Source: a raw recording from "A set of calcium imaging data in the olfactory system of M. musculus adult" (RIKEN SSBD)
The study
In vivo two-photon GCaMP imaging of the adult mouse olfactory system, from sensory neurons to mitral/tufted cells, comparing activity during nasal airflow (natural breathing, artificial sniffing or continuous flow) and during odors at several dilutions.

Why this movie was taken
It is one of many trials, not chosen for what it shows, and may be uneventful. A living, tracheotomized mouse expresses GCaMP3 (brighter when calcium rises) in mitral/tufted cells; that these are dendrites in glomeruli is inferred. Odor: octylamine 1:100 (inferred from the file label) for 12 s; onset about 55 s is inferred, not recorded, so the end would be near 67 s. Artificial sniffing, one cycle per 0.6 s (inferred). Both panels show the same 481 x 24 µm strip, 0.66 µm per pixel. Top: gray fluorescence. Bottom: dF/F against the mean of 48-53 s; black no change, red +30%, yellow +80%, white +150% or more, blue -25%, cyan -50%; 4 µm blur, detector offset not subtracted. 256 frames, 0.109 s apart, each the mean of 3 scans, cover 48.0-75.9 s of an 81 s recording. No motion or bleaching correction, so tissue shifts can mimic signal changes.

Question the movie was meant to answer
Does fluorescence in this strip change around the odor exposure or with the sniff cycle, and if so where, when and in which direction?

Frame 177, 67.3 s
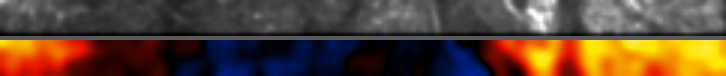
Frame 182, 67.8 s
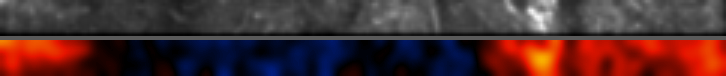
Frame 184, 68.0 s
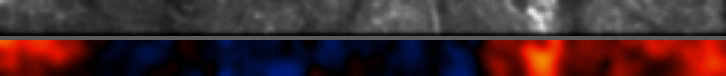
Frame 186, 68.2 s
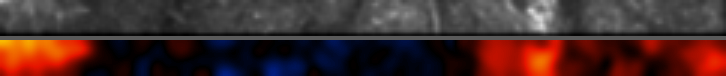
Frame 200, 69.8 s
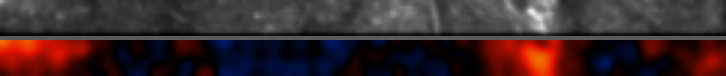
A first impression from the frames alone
Slow-building tufts keep following the sniff for about 8 s after the odor, after one weak beat at odor end. Seen: these tufts fall to about 20% near 68.0 s, rebound to about 37% at 68.2 s, then rise every 0.6 s in steps that shrink until they reach about 4% at 75.9 s. The far-end tufts empty over the same period. The notes record a similar trough and rebound in three other octylamine trials, and a pre-odor sniff modulation below 1% here. Inference: the plain sniff has become an effective stimulus for one set of tufts. Octylamine held in mucus or tubing and re-released with each breath is the simplest explanation. The near-missed beat and sharp return also fit an off response, release from presynaptic inhibition, or lasting sensitization of sensory neurons to airflow.

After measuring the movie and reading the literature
After-odor sniff pulses in two bulb patches
In all four repeats of one odor in one field of view, two patches of a mouse's smell center kept pulsing with each sniff of supposedly clean air for at least eight seconds after the odor should have ended, and in one patch the pulse came later within the sniff as the odor wore on; why is untested, and odor lingering in the nose or tubing is the most likely cause.

The cause cannot be tested with these files: there are no blanks, odor detector traces, sniff pauses, other dilutions or axon-terminal recordings. What follows is one preparation, four trials of one odor.

Each artificial sniff drives mitral and tufted cells through sensory axons, so an odor-excited glomerulus should pulse with the sniff and stop with the odor. The first glomerulus (B) and the far-end tufts (F) do. The slow-building tufts (A) and those on the middle side of the beaded patch (D) do not. In 4 of 4 trials A pulses at 0.5-0.9% before odor, 5.2-5.9% late in odor and 5.8-6.7% just after, and is still pulsing when the file ends. The reader's trough and rebound are confirmed. In-plane motion is negligible, the gray panel agrees, and averaging or display could not make A beat while F is silent in the same frames. Focus was not measured.

The weak beat at odor end is present in A in 4 of 4 trials and in D in none, so no sniff was missed. About half of the weakness is a beat riding on a falling signal; the rest depends on seven frames per trial.

A's beat also comes later within the sniff, in 4 of 4 trials: from 28-93 ms to 241-257 ms, while D shows no such trend. Windows that do not cross odor end show no special jump there. Published delays with dilution or adaptation are 3-24 ms. That could cover the last 16-29 ms, after odor, but not the whole slide. The larger part is compatible with an early odor-locked beat fading while a late beat grows and outlasts it, though that fit is too flexible to prove it.

I favor residual octylamine with adaptation, about 50%. Incomplete clearance is a published cause of small after-transients under artificial inhalation. Several results count against it. B responds first yet leaves no after-beat, and D responds last in 4 of 4 trials, which does not suggest high sensitivity. A's reduced beat is followed by a full one, and D's beats grow after odor in 2 of 4 trials. Off response or release from inhibition (20%), sniff-gated after-discharge (13%) and a sensitized airflow response (12%) remain. The last fits A poorly, because its late beat comes after its weak pre-odor rhythm in 4 of 4 trials, only about 2 standard errors in the main one; it is not excluded for D.

Long post-odor activity in mouse glomeruli is already known. What may be left as new is the size of the after-beats and the timing change in one territory. The likely source paper could not be read.

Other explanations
1. Off response or release from inhibition, about 20%. For: D's beats grow after odor end in 2 of 4 trials, E rebuilds over 8 s, A's weak beat is followed by a full one. Against: A's late beat already grows during the odor and there is no larger phase step at odor end than before it (14-32 ms versus 21-42 ms).
2. Sensitized airflow response, the finding's own inference, about 12%. For: weak pre-odor sniff rhythm; D's post-odor phase (135-176 ms in the last window) overlaps its pre-odor phase (119-192 ms). Against, in A: pre-odor 177±29, 141±27, 116±41, 185±24 ms versus 241-257 ms at the end, later in 4 of 4, though only about 2 SE in main; a clock error of 0.003 Hz would move this comparison by about 40 ms.
3. Sniff-gated after-discharge of mitral/tufted cells, about 13%. No test here separates it from residue.
4. Artefact of motion, focus, projection or processing, about 5%. Frames are 3-scan means with 5.5 frames per sniff, which blurs but cannot create a beat in A and D while F is silent in the same frames. The dF/F projection is not the source: the gray panel agrees. The 4 µm blur cannot carry F's beats to A, some 330 µm away. Focus change was not measured.

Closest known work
Nearest: PMC6597857 (opened). Two-photon imaging with artificial inhalation; small transients just after odor attributed to likely incomplete clearance. Left as new: beats of full in-odor size for at least 8 s in 2 of 5 regions, and the later-moving phase in 1 of those 2.
PMC13066794 (opened): odor-specific post-odor activity in mouse mitral/tufted glomeruli through a 50 s interval, odor timing checked by PID. Differs: mostly separate ON and OFF ensembles; no sniff-cycle timing in passages read.
PMC4672005 (opened): lower concentration and adaptation both delay mitral/tufted responses, medians 2.9 and 4.1 ms, 15-24 ms for sharp ones. Same direction; far smaller than the full slide here.
PMC6397952 (opened): cells signalling concentration decrements sniff to sniff. Differs: not an 8 s tail.
PMC3578271 (opened): 2% of responding glomerular regions show OFF responses. Differs: transient, offset-only.
PMC7378796 (opened): sniff-locking and odor-evoked phase shifts. No post-odor tail in passages read.
PMC3610170 (opened): odor offset can give apparent responses through sniff bursts. Differs: here the clock is regular.

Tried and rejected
Missed sniff: rejected, D beats normally on that cycle 4 of 4. Fully skipped beat: weakened, about half is recovered by a decay-plus-beat fit. Motion: rejected in plane. Window overlap hiding a phase jump (first version used 3 s windows): retested without overlap, steps at odor end are no larger than earlier ones. Frame-clock error: the absolute slide would change by -51 to +72 ms for 1.655-1.667 Hz, but the A-D lag change does not depend on it. Spill-over from B: unlikely, the A-D lag is uniform over the outer 60 columns and B is silent after odor. Latency growth alone for the whole slide: withdrawn. Sensitivity argument that A precedes or ties F in all trials: withdrawn, fails in other2, and D starts last. Single exponential decay: for A a line fits better in 4 of 4; for D an exponential is better in 2 of 4; no time constant claimed. Carry-over: A's gray baseline varies by under 6% without a consistent trend.

